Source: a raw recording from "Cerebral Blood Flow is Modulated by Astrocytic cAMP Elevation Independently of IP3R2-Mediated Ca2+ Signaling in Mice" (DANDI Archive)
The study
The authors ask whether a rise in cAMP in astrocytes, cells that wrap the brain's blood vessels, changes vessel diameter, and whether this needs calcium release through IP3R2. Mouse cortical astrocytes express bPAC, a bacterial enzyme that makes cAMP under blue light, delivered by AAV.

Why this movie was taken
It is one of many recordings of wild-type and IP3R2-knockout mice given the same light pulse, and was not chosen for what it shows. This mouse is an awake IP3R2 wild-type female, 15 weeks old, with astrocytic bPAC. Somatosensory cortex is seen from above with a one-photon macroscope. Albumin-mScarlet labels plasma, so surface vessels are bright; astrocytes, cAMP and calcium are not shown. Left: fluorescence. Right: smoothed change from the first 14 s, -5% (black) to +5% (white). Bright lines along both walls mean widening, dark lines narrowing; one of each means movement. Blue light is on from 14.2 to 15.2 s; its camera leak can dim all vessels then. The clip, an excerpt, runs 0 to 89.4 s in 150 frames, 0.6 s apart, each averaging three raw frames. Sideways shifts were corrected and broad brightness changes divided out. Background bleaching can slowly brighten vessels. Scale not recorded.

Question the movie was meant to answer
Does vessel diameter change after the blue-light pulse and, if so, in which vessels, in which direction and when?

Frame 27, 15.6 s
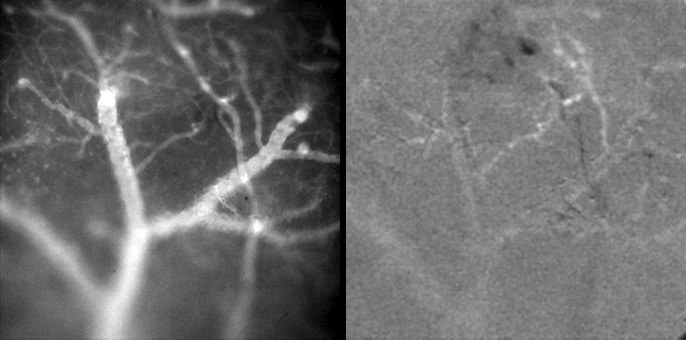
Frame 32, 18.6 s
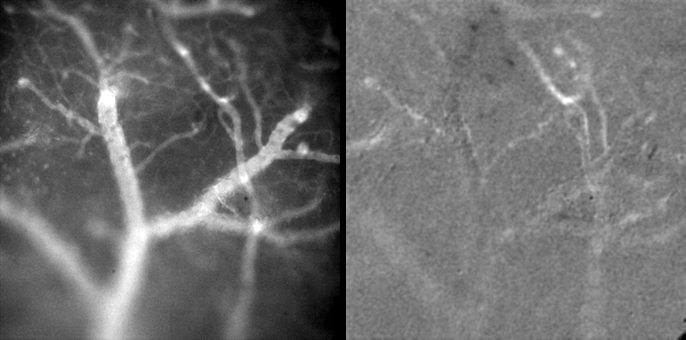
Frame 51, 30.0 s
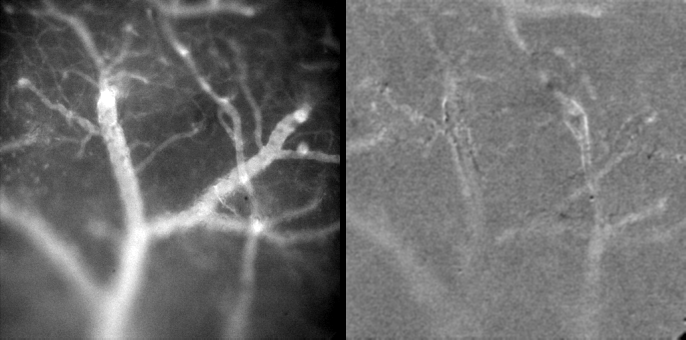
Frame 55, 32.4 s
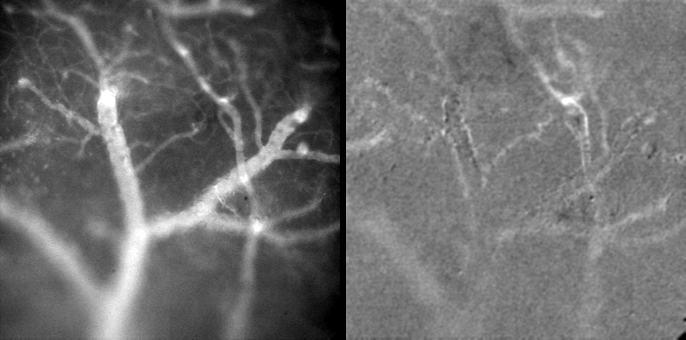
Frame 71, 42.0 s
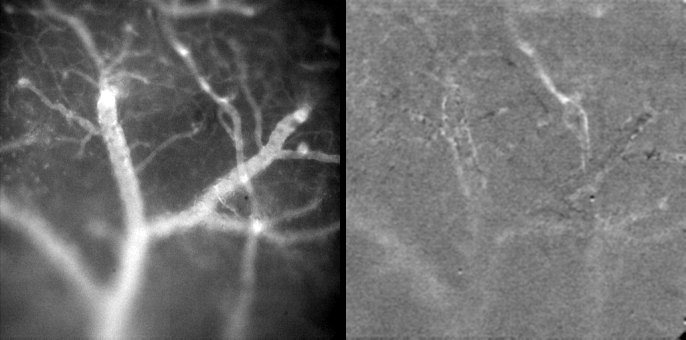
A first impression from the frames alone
Long arteriolar dilation starting 3 to 4 s after the pulse and lasting about 25 s, no larger than the spontaneous one before light. Frames: both loop walls are bright at 18.6, 30.0, 32.4, 37.8 and 42.0 s, with brief lapses (27.6, 40.8 s), ending in constriction at 46.8 s. The notes put the loop at about 8% wide on average. The pre-light dilation was as large but had already ended by 15.6 s, so duration is what stands out. Inference: an astrocytic cAMP signal to smooth muscle could hold the muscle relaxed, but arousal, a direct effect of blue light, or chance would look the same. My notes record that a second recording from this mouse lacked it, which lowers confidence.

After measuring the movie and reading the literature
Brain arteriole stays wide after a light pulse
In one of six recordings, part of one small surface artery of an awake mouse's brain largely stopped narrowing and stayed about 7 to 9% wider for roughly 12 to 29 s after a blue-light pulse, but a nearby vein had begun to swell before the light, so arousal or movement may be the cause rather than the light-made signal in astrocytes.

Cortical surface arterioles in awake mice constantly widen and narrow. Did a 1 s pulse meant to raise cAMP in astrocytes change that here? The decisive tests could not be run: there is no behaviour record, no bPAC-free or light-free control, no repeat pulse on this vessel, and only 14 s before light. The cause is untested.

What is seen is narrower than first reported. In 1 arteriole, in 1 of 6 movies, 2 of 5 stretches are clearly wider by half-maximum after light: the loop's right arm (+8.9% at 18.6-45 s) and the stretch before the venous crossing (+6.9%). Peaks match the spontaneous dilation before light (13.5 against 12.9%); the narrow phases are what weaken (10th percentile -6.1%, then +3.7%, then -7.1%). The duration is not firm. It is 29.4 s above the pre-light median, 23.4 s (loop) or 12.0 s (before the crossing) above the whole-trace median, and about 11-12 s after detrending. Long runs above the pre-light median also occur in 3 of 5 other movies, away from the pulse, mostly with baseline drift. Stationary vasomotion rarely gave such a run at this delay (0 and 1 of 5000), but slower changes of state are not excluded. The loop's width change is at one wall; defocus is unlikely but tested on few frames.

In 4 of 6 venous segments the vein begins to widen at 10.2-12.6 s, before the light, near the first arteriolar dilation and the largest frame-to-frame change (13.2 s). A slow rise to 3-4% and decay is clear in 2 of 6, on one vein. Its later part correlates with image sharpness, so focus may contribute, but sharpness there was unchanged at 9-14 s. Sustained arterial dilation with a slow venous component is known in locomotion. I therefore favour, at about 45%, an arousal or movement episode already under way. The -8% dip at 16.2 s counts against it, because it gives the plateau its own onset.

The plateau does not repeat in 4 of 5 other movies. Knockout 415 shows a shorter dilation from about 17.5 s. That fits a light effect without IP3R2, but also a startle: opsin-free controls dilated under the LED in a similar set-up, and blue light can relax arterioles directly.

The source paper could not be read; its title claims the general effect, and another astrocytic cyclase raised cortical flow. What remains new is a possible suppression of narrowing in one vessel, worth testing with behaviour-sorted trials and bPAC-free controls.

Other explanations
Astrocytic cAMP (bPAC) relaxing the arteriole, about 20%. For: wide from about 2.6 s after light, fewer constrictions, source title, partial repeat in 1 of 2 knockouts. Against: absent in the same mouse's other field and two other wild types; vein starts before light; cAMP not imaged.
Startle or seeing the LED, about 15%. For: a similar 2023 set-up found dilation in opsin-free controls (17.9% maximum within 10 s) and suggested visual sensing and startle (PMC10487464). Against: transient there, about 10 s.
Slow or non-stationary spontaneous vasomotion, about 10%. For: long runs elsewhere and baseline dependence. Against: loss of the floor in the loop and its return at 46 s.
Direct blue-light relaxation of smooth muscle, about 5%. For: shown in naive mice. Against: veins unaffected there, widened here; dose here unknown.
Focus, tilt or bleaching artefact, about 5% for the loop. A sharpness/brightness change at upper right covers about 13-48 s. Within 18-45 s the loop is as wide with it off (+9.9%, only 4 frames) as on (+8.8%), but the two still correlate weakly there (0.24) and over the clip (0.30); before light and late the sign is opposite (-0.76, -0.55). The upper stretch is affected and should not be read as diameter.

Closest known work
Nearest opened: PMC10487464. Same plasma label, thinned skull, awake macroscope and blue LED (3 s, 3 mW); astrocytic Opto-alpha1AR. Arterioles dilate 14.5%, controls 17.9%. Same: light-locked arteriole dilation of this size. Differs: Gq not cAMP, about 10 s, no vein time course in passages read. Left as new here: only a longer loss of narrowing, in one arteriole, cause untested.
PMC5290324 (opened): blue light dilates arterioles in naive mice, not veins; fibre light, no opsin.
PMC12554215 (opened): red-light DdPAC in astrocytes raises cortical flow in anaesthetised mice, no change in naive controls; no vessel diameter in passages read.
PMC7556878 (opened): sustained arterial dilation and slow venous component during locomotion; no astrocyte stimulation.
PMC9780254 (abstract only): astrocyte calcium supports sustained dilation in awake mice.

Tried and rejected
Stationary vasomotion (simulations). Focus or tilt as main cause of loop widening. Sideways motion: subregion shifts under about 0.25 px, largest near 63 s, outside the plateau. Upper-stretch brightening as dilation: half-maximum width is not raised in up1 (-1.3%) and is +2.9% in up2. Plateau across movies. A fixed 29 s duration: rejected as baseline dependent. 
Processing: averaging three raw frames (0.6 s) cannot make a 12-29 s plateau. Dividing out broad brightness could shift fixed-threshold widths, less so half-maximum. The view merges depths, so defocus can change apparent width. The excerpt leaves 14 s of pre-light baseline out of a 1600-frame recording, so the light-free rate of long wide periods cannot be measured; this is the main weakness.

